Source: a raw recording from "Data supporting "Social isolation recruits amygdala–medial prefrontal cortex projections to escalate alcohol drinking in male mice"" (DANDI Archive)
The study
The authors image neurons of the basolateral amygdala or medial prefrontal cortex in male mice, before or during social isolation, in a cued two-bottle drinking task and a resident-intruder task. In some prefrontal recordings amygdala axon terminals are stimulated optogenetically. They ask how isolation and this pathway affect alcohol drinking and neural responses to alcohol and social contact.

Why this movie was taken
It is one trial (16 of 30) of a 10% sucrose versus water session before isolation, both bottles offered, without optogenetic stimulation. Freely moving male mouse Cohort13b-M2-3; prelimbic cortex, one-photon miniscope through a GRIN lens. GCaMP7f brightens when a neuron is active. Left: background-filtered fluorescence. Right: rise above each pixel's 25th percentile in this clip (a difference, not dF/F). The clip runs 0 to 59.7 s, 200 frames about 0.3 s apart, each averaging 3 raw frames. Cue light at 9.8 s signals about a minute of access, so the clip ends before access does. Licks: water, 1 at 15.8 s; sucrose, 5 from 31.2 to 32.0 s. Scale not recorded; no motion or bleaching correction was added. The animal is not visible. The clip was not chosen for its content and may be uneventful.

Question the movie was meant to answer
Does fluorescence of prelimbic neurons change around the cue or the licks, and if so where and when?

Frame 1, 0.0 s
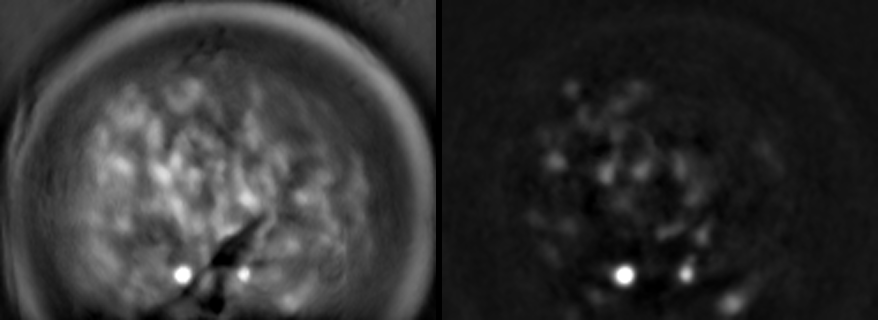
The prelimbic cortex, a medial prefrontal area, is active in a sparse, uneven way about 10 s before the cue. Its pyramidal neurons combine cortical, thalamic and amygdala input with local inhibition, and known work links their output to cue evaluation and reward seeking. When a neuron fires, calcium enters through voltage-gated channels and binds GCaMP7f; the signal rises within a few hundred milliseconds or less and fades more slowly as calcium is cleared, so it reports recent spiking rather than single spikes. Labelled cells and out-of-focus neuropil fill the field under the lens with mottled resting fluorescence, crossed near one edge by a dark, branching band that is probably a blood vessel absorbing light.

Two compact, soma-sized sources on either side of this vessel already stand far above their own low level for the clip, the larger one most strongly, so these neurons have probably just fired a burst. A dimmer group in the central field and one cell near the lower edge are modestly raised, while most of the tissue sits near its baseline. This activity precedes both cue and licks, so it reflects ongoing or behaviour-related firing of unknown cause. The test is whether these or other neurons change at the cue (9.8 s), the water lick, or the sucrose bout.

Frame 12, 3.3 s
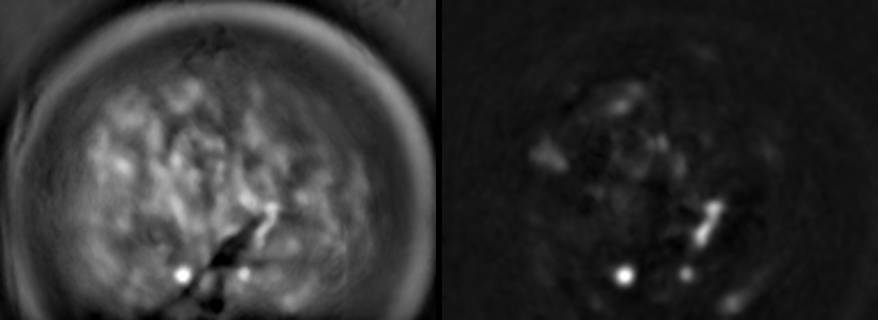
A new local signal rises beside the upper end of the vessel while the central group quiets, so activity is shifting between small sets of prelimbic cells more than 6 s before the cue. The elongated source along the vessel is weakly raised at first, climbs mainly after about 2 s, and by 3.3 s has a second lobe near the vessel tip. This probably reflects calcium entry in one or two neurons, or a soma and its process, partly hidden by the vessel. A local change in vessel width or position could also uncover fluorescent tissue; the compact sources stay in place, which argues against a whole-field shift.

Both compact neurons are already past their bursts. The smaller one fades visibly over seconds. The larger one looks constant only because the display is saturated: its flanks fall by about a third between 0 and 3.3 s, as expected when firing slows and calcium is cleared. Two patches near the upper and outer edges of the active field brighten over the first second and then ease, so these cells took a brief turn of their own.

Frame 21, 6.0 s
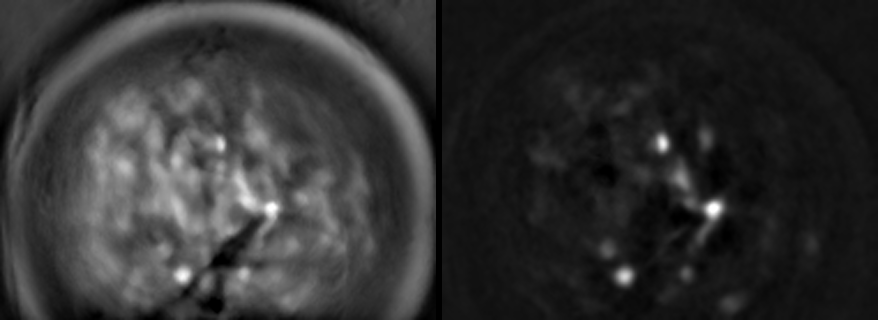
A fresh set of prelimbic cells becomes active about 4 s before the cue, in steps rather than all at once. A wedge-shaped source beyond the vessel tip climbs from about 4 to 5 s and then holds. A soma-sized cell near the large compact neuron switches on between 4.8 and 5.1 s, then begins to dim. Between 5.4 and 6.0 s, a central cell and the lobe at the vessel tip brighten sharply, with weaker rises in the central cell's neighbour and in a small cell between the wedge and the tip. Such fast, compact rises fit spike bursts with calcium entry; their near-coincidence could reflect shared input, an unseen movement by the mouse, or chance.

The tip lobe surges while the lobe lower along the vessel keeps fading, so these are probably two neurons, and a simple shift of the vessel is less likely. The large compact neuron continues its smooth, slow decline with no new rise, so it is probably firing little. The upper and outer patches also fade. None of this can be a response to the cue or licks.

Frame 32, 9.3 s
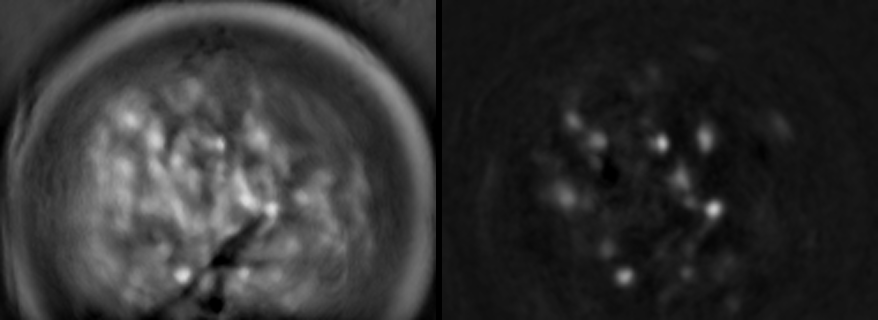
Prelimbic activity passes to another set of cells just before the cue, while the central cell fires again. The central cell peaks near 6.3-6.6 s, falls by about a third to 7.8 s, rebounds to a second peak at 8.4 s and then declines; the rebound fits a second spike burst on top of incomplete calcium clearance. The vessel-tip neuron peaks near 6.6 s and fades steadily, and the wedge-shaped source beyond it changes little. The central cell's neighbour, weak until about 8.1 s, brightens clearly by 8.7 and 9.3 s. Across the field, a diffuse signal from about 7.8 s becomes a soma-like spot, and two more cells nearby, one of which first rose briefly near 7.2 s, stand out by 9.3 s. These cells are probably starting to fire, but their rise precedes the cue at 9.8 s, so it cannot be a response to it and sets a moving baseline for judging one.

Thin signals along the vessel's two sides come and go in partial alternation, suggesting small tissue or vessel movements. They are much weaker than the lower lobe was near 3 s, so they do not by themselves explain that lobe away.

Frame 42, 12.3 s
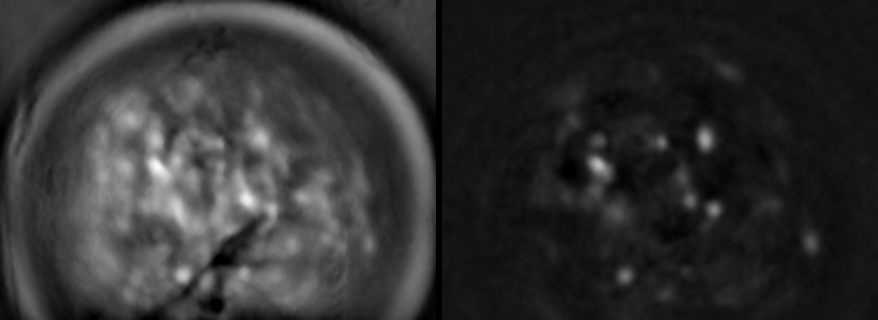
The cue at 9.8 s brings no immediate calcium rise shared by many prelimbic cells; individual neurons keep taking turns. About six sources start to rise in the next 2 s, close to the usual five for any 2 s of this recording, although the background filter would hide a uniform rise in diffuse neuropil. The central cell's neighbour strengthens through 10.2 s, stays high to about 11.4 s, then eases. Its rise began before the cue, so the cue cannot have started it, though it could have added to it. The central and vessel-tip neurons, the wedge-shaped source and the large compact neuron all end dimmer, consistent with less firing and calcium clearance.

Further rises follow at a delay. Between 10.8 and 11.4 s the small cell beside the vessel tip brightens again, then partly fades; it already fired near 6.6 s, so this burst is not specific to the cue. Across the field, an elongated source appears by 11.4 s and is strong by 12.3 s, when a cell near the outer edge also stands out. Onsets more than a second after the cue could accompany orienting or approach, but similar turnover preceded it, so one trial cannot separate response from coincidence. No lick has occurred yet.

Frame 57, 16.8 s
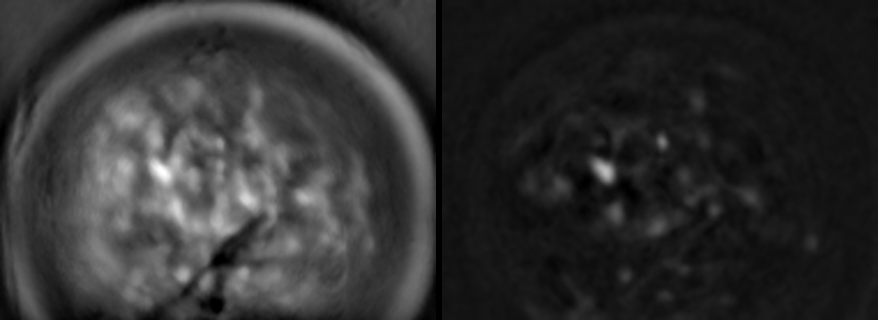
Prelimbic activity keeps passing between small groups of neurons after the cue, and no population-wide rise accompanies the water lick at 15.8 s. The central neuron that fired before the cue bursts again from 12.6 to 13.8 s, while a larger soma below the elongated source brightens to about 14.1 s; both then fade over seconds, consistent with slowing firing and calcium clearance. Starting more than 2 s after the cue, these bursts could accompany approach, shared input or chance. The vessel-tip neuron flickers up near 13.5 s before it and the outer-edge cell decline.

The elongated source dims to 14.4 s, then strengthens from 15.0 s through 16.8 s. This second rise is centred about half a soma away from the first, so it is probably an overlapping neighbour, and it begins before the lick. A central patch also starts rising by 15.3 s, is brightest at 16.2 s and partly fades, so the lick cannot have started it. The closest candidate for a lick-related change is a soma-like cell beyond the elongated source: flat until 15.9 s, it rises from 16.2 s onward. One lick cannot establish a link. Fine lines along the vessel at 16.8 s suggest slight tissue movement.

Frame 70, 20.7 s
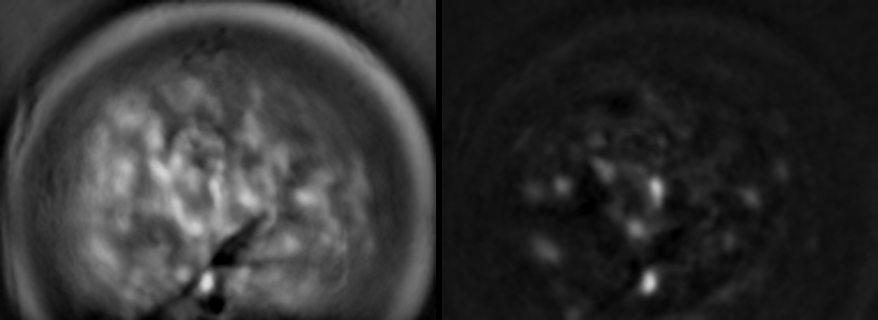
Prelimbic activity is handed on again after the water lick, ending in a near-synchronous burst in a few cells about 5 s later. The elongated source peaks near 17.4 s, then dims over the next 3 s, consistent with slowing firing and calcium clearance. A soma-like cell beside it, already weakly raised at 16.8 s, strengthens to 18.0–18.6 s before fading. Another cell nearer the field's edge emerges around 18.6 s and stays modestly raised, so these neighbours peak in sequence, not together.

Between 20.1 and 20.7 s three separated sources brighten sharply: a narrow central one, a rounder one below it, and a compact cell beside the lower vessel. Their fast, compact onsets fit spike bursts with calcium entry, perhaps driven by shared input or an unseen movement; a slight focal shift could contribute, since the vessel's margins also change. No lick occurs here, and the delay makes a direct response to the water lick unlikely.

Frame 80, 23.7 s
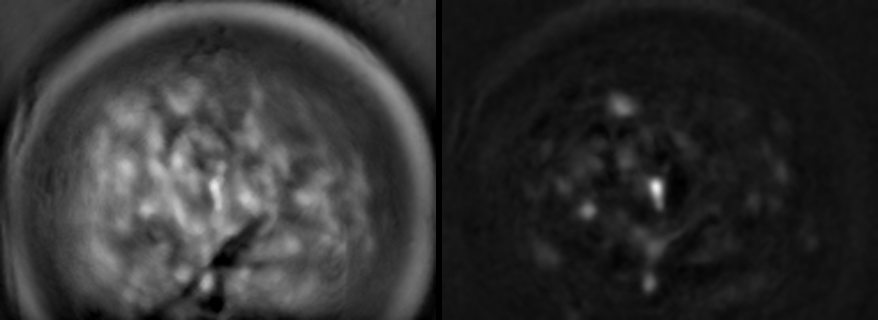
The three prelimbic cells that rose together at 20.7 s now part ways, so their shared onset did not become lasting joint activity. The narrow central neuron keeps climbing to about 21.9 s, near the display limit, and its unsaturated flanks show it down by about a third at 23.7 s. Its firing has probably slowed, and its tapering lower end may be a proximal process or an overlapping cell. The rounder cell below it and the one beside the lower vessel peak at 20.7-21.0 s and lose more than half their signal by 23.7 s, as expected when a short burst ends and calcium is cleared. This divergence weakens a focal shift as the common cause of the three rises.

Two other neurons take their turn: a compact cell on the far side of the rounder one, faint at 22.2 s and clear from 22.8 s, and an upper cell that strengthens from 23.1 to 23.7 s. The line along the vessel's margin at 22.2 s is nearly gone by 22.8 s and back at 23.7 s, suggesting slight movement rather than firing. No lick occurs, so this turnover is again not lick-driven.

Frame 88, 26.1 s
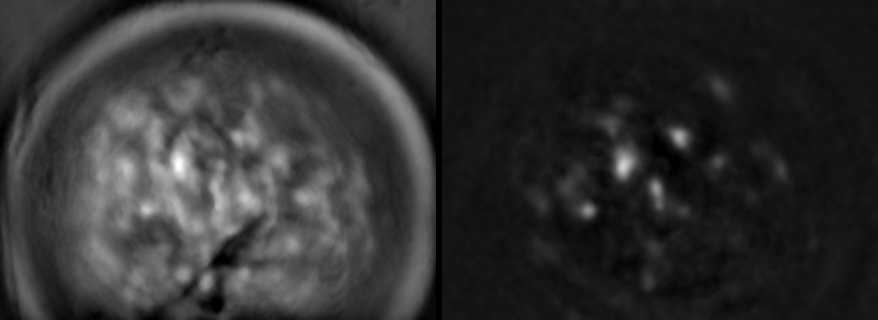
Prelimbic activity passes to two new strong sources during a lick-free stretch, about 5 s before the first sucrose lick. A compact neuron above the narrow central one, barely visible at 24.0 s, is bright by 24.6 s, peaks around 24.9-25.2 s and then eases, which fits a spike burst followed by slower calcium clearance. A larger soma-like source between these cells and the field's outer side was only diffusely raised, then climbs sharply from 25.2 to 26.1 s and is still rising. Its neuron has probably begun to fire strongly, though overlapping cells could contribute.

The narrow central neuron dims steadily, so its prolonged firing is probably slowing. The compact cell seen from 22.8 s strengthens until about 24.6-24.9 s before fading, while the upper cell declines throughout.

Several weaker patches emerge with the large soma by 25.8 s. Shared input is possible, but the vessel-margin signal disappears just beforehand, so slight movement may contribute to them. These rises could accompany approach to a bottle, but the mouse's behaviour is unseen.

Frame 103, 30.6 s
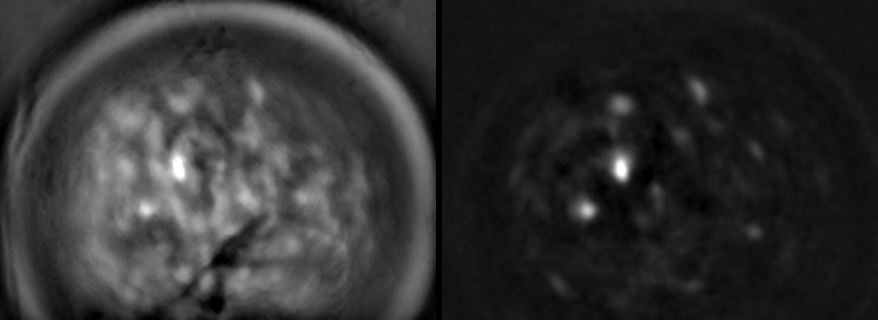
Prelimbic activity now concentrates in a few neurons that stay active for seconds, just before the first sucrose lick at 31.2 s. The large soma keeps climbing to about 28.2-28.5 s; the display saturates, but its flanks show a loss of only about a tenth by 30.6 s. The large compact neuron lost a third in a similar time at the start, so this neuron is probably still firing, perhaps less than at its peak. Its signal tightens into a compact lower core while a dimmer upper shoulder persists, so an overlapping cell or process may contribute.

The upper cell that was active near 23.7 s fires again between 27.0 and 27.6 s and stays raised. The smaller compact cell, which had dimmed, also re-brightens by 28.2 s and largely holds. A second upper cell across the field joins from 29.1 s and is strong by 30.0 s. The narrow central neuron and the compact one above it fade, as do most of the weak patches.

These staggered onsets precede sucrose contact, so they cannot be lick responses; approach or anticipation is possible but unseen. The vessel-margin line returns briefly at 27.6 s, but the bright somata outlast it, which argues against movement as their cause.

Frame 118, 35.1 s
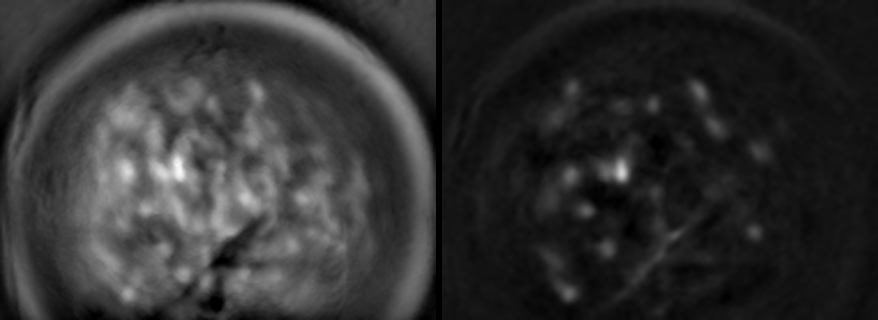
Prelimbic cortex shows no calcium rise shared by many cells during the sucrose bout (31.2-32.0 s), but one neuron starts to rise at its first lick. Immediately beside the large soma, a second source steps up in the frame at 31.2 s, is clear by 31.8-32.1 s and nearly as bright as the soma at 33.0 s, then eases to a weak remnant at 35.1 s. This fits a spike burst followed by calcium clearance. With frames 0.3 s apart, its spiking could have begun just before contact or with it, so taste is not required; licking movements, approach or chance could explain it. It also lies where the second part of the elongated source rose from 15.0 s, before the water lick, so it is probably the same neuron and not specific to sucrose.

The large soma, the smaller compact cell and the upper cell above the soma all decline, so the neurons active before contact are probably slowing. The soma-sized cell that fired at 5.1 s fires again from about 32.1 to 33.0 s, just after the last lick, and a cell near the lower edge strengthens by 34.2 s. At 35.1 s several more patches emerge, but the vessel-margin line is at its clearest, so slight movement may contribute to those.

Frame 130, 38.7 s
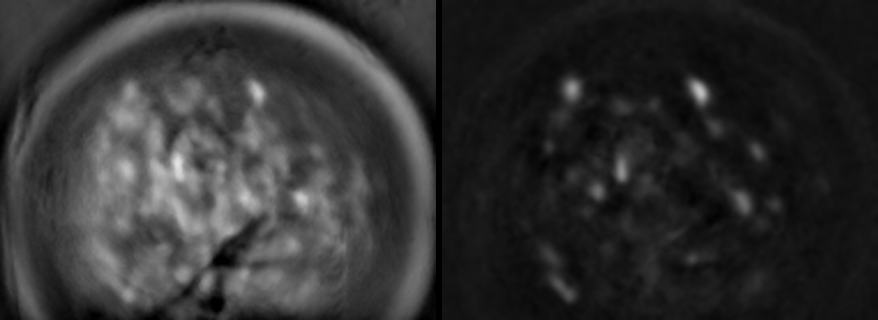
Prelimbic activity moves from the centre toward the outer parts of the field, 3 to 7 s after the last sucrose lick. The strongest central source dims steadily and narrows as its side shoulder is lost by about 37.5 s, consistent with slowing firing and calcium clearance. An upper-central cell rises briefly at 35.7-36.3 s, then fades.

The elongated upper cell, already raised at 35.1 s, climbs unevenly, is brightest at 37.5-38.1 s and stays strong, so its neuron is probably firing repeatedly. A cell beyond the vessel tip switches on sharply between 37.5 and 38.1 s; another upper cell and a small one beside the central source strengthen by 38.7 s. These staggered rises follow the bout by 5 s or more, so direct lick responses are unlikely; post-consumption behaviour or ordinary turnover could explain them.

The vessel-margin line largely fades by 36.9 s while several upper cells persist, so movement alone does not explain the patches seen at 35.1 s. One beyond the vessel disappears with the line and remains doubtful.

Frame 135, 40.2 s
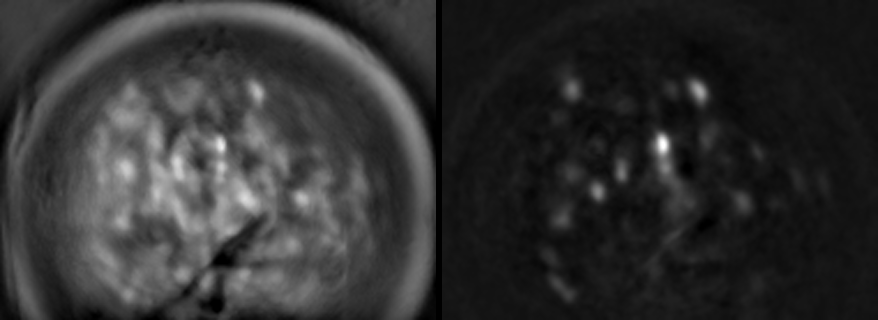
The central prelimbic neuron, last active before the water lick, begins to fire strongly again about 8 s after the last sucrose lick. It is not distinct at 39.3 s, appears at 39.6 s and climbs steeply to become the field's strongest source by 40.2 s, at the place where bursts occurred at 6, 8 and 14 s. A rise this fast, in so compact a spot, fits a spike burst with calcium entry, and its return shows one cell taking repeated turns with and without nearby licks. A dimmer tail extends from it toward the vessel tip, clearest at 40.2 s. This could be its dendrite filling with calcium, an overlapping cell or active neuropil. The vessel-margin line also strengthens at 39.9-40.2 s, so slight movement may add to the tail, but hardly explains the bright soma.

The small cell beside the older central source peaks near 39.3 s and then eases, while that source keeps fading. The cells beyond the vessel tip dim, so their firing has probably slowed; the two strong upper cells remain raised, one weakening. With no lick here, this looks like continuing turnover, with the cause unseen.

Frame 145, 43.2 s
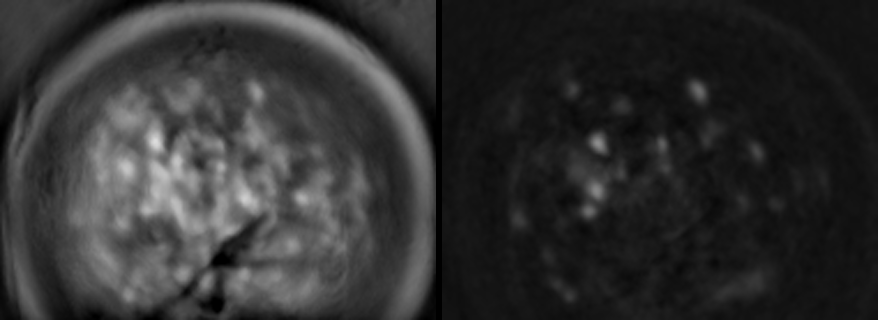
The central prelimbic neuron's burst ends while firing passes to a pear-shaped cell across the centre, about 9 s after the last sucrose lick. The central neuron is brightest at 40.2-40.8 s and falls to a weak remnant by 43.2 s, a decay over 2-3 s that fits calcium clearance once strong spiking stops. Its dim tail is still faintly visible at 42.6 s, after the vessel-margin line has gone, so a dendrite, overlapping cell or active neuropil is somewhat more likely than movement.

The pear-shaped neuron, which was moderately active just before and at the cue, is absent at 40.2 s, clear by 40.8 s and peaks near 41.1-41.7 s, easing only slowly, so it is probably still spiking. The smaller compact cell below it, active before the sucrose bout, switches on again between 41.7 and 42.3 s and holds, while its immediate neighbour dips and then recovers. A cell beyond the vessel strengthens from 41.7 s.

A diffuse band near the lower edge from 42.3 s could be neuropil or slight movement. With no licks here, these staggered onsets again look like ongoing turnover among cells seen before.

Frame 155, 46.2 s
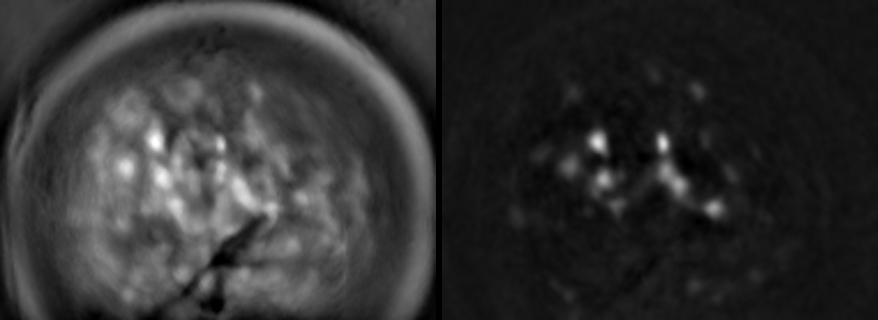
Prelimbic firing first passes to two neurons in turn, then several cells become active almost together, about 14 s after the last sucrose lick. Next to the pair left from the previous burst, one neuron emerges at 43.8 s, climbs to about 45.0-45.3 s and is dimmer by 46.2 s. It lies within a soma's width of the source that rose during the sucrose bout, and may be that cell or one overlapping it. A second, between the pair and the vessel tip, appears by 44.7 s, is brightest at 45.0 s and then eases slowly. Both fit spike bursts followed by calcium clearance, while the older pair and most upper cells fade.

Between 45.6 and 46.2 s the central neuron, already rising from 45.3 s, surges. The pear-shaped cell across the centre re-brightens, the vessel-tip cell switches on, and weaker neighbours join. The central and vessel-tip cells also rose together at 5.4-6.0 s, so shared input to this pair is plausible, although the central neuron fired near 40 s without the tip cell, and chance or an unseen movement remains possible. Faint bridges link the sources toward the vessel tip, perhaps dendrites or neuropil. The bright vessel-margin line of 43.8 s is absent, making tissue shift a weaker explanation. Without licks, this is not a direct lick response.

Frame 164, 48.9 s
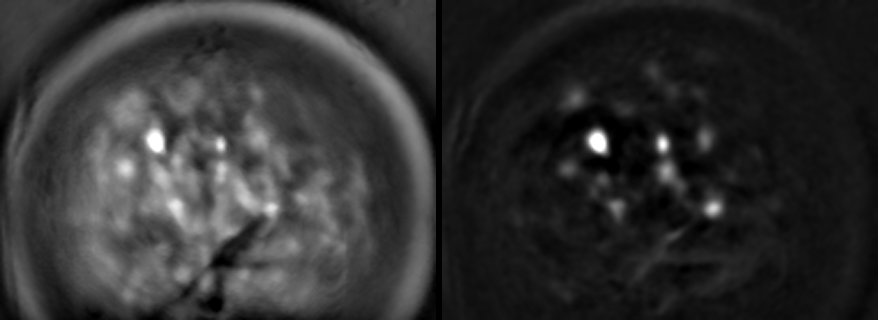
The pear-shaped prelimbic neuron fires strongly and stays active about 15 to 17 s after the last sucrose lick, while the other cells of the near-synchronous group go separate ways. It climbs steeply from 46.2 to about 47.4 s and remains the strongest source to 48.9 s. Its centre saturates the display, but its flanks also stay level from 47.4 to 48.9 s, so continued spiking probably holds its calcium up. The dark halo around it is more likely produced by background filtering than by inhibition of neighbours.

The vessel-tip neuron peaks near 47.1-47.4 s and then eases slightly, and the central neuron stays high, dipping to 47.7 s and peaking again near 48.6 s. Of the two overlapping cells between them, the lower has been fading since about 45 s, while the upper peaks near 47 s before easing, so they are separate neurons with staggered bursts. Any shared input started these cells together without keeping them in step.

The cell below the pear-shaped neuron dims steadily, a triangular neighbour strengthens modestly, and the central cell's oval neighbour emerges again from 48.0 s. The vessel margin darkens at 46.8 s and brightens at 48.9 s, suggesting slight movement, but the bright somata persist through both. No lick occurs.

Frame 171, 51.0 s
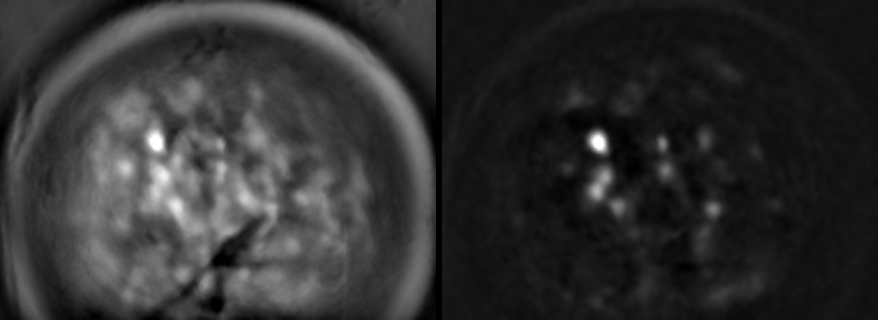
Prelimbic firing passes to a two-lobed source between the pear-shaped neuron and its triangular neighbour, about 18 to 19 s after the last sucrose lick. This source is only a faint haze at 49.8 s, takes shape by 50.4 s and brightens through 51.0 s, with its lower lobe slightly ahead. The lobes are probably two adjoining neurons: the lower lies where a small cell rose alone at 38.7-39.3 s, and the upper where a source rose during the sucrose bout and before the water lick. Their joint rise over about a second suggests repeated spiking rather than one abrupt burst. The upper neuron's return here, far from any lick, weakens its case as a sucrose response.

The pear-shaped neuron still saturates the display, but its flanks lose about a quarter between 48.9 and 51.0 s, so its firing has probably begun to slow. Meanwhile the central and vessel-tip neurons dim steadily, and the oval cell eases after about 49.5 s, consistent with slowing spiking and calcium clearance. The triangular cell changes little.

The vessel-margin line fades by 49.5 s, before the new source appears, which argues against movement as its cause. Diffuse bands below the vessel tip and near the lower edge from about 50.4 s could be neuropil or slight tissue shift. No lick occurs, so this remains ongoing turnover.

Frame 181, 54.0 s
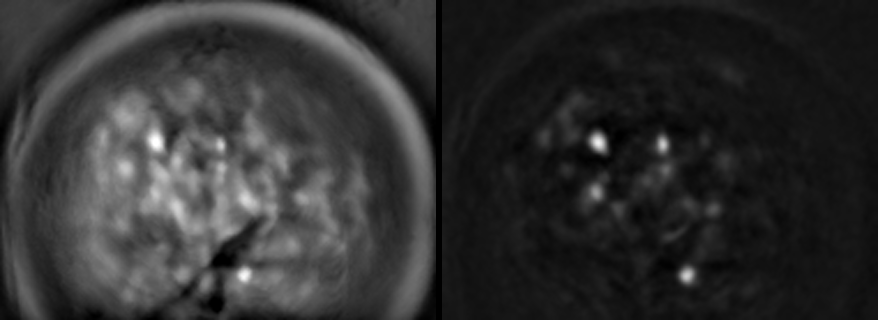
Two prelimbic neurons fire in turn about 20 to 22 s after the last sucrose lick, while the previously active group winds down. The central neuron, which had been fading, re-brightens between 51.9 and 52.5 s, peaks near 52.8-53.1 s and then eases, so it has probably fired a fresh burst on top of incomplete calcium clearance. The compact neuron beside the lower vessel that was bright at the start is barely visible at 53.1 s, clear by 53.4 s and strong at 54.0 s, a steep onset that fits a new burst. The faint vessel-margin line at 54.0 s appears after this rise began, so movement is an unlikely cause.

The two-lobed source peaks near 51.6 s. Its upper lobe then fades much faster than the lower, again as two adjoining neurons would. The pear-shaped neuron falls clearly to about 52.8 s and then holds through 54.0 s, suggesting that its prolonged firing has eased to a lower rate rather than stopped. The diffuse lower-edge band also fades. Without licks, this remains ongoing turnover.

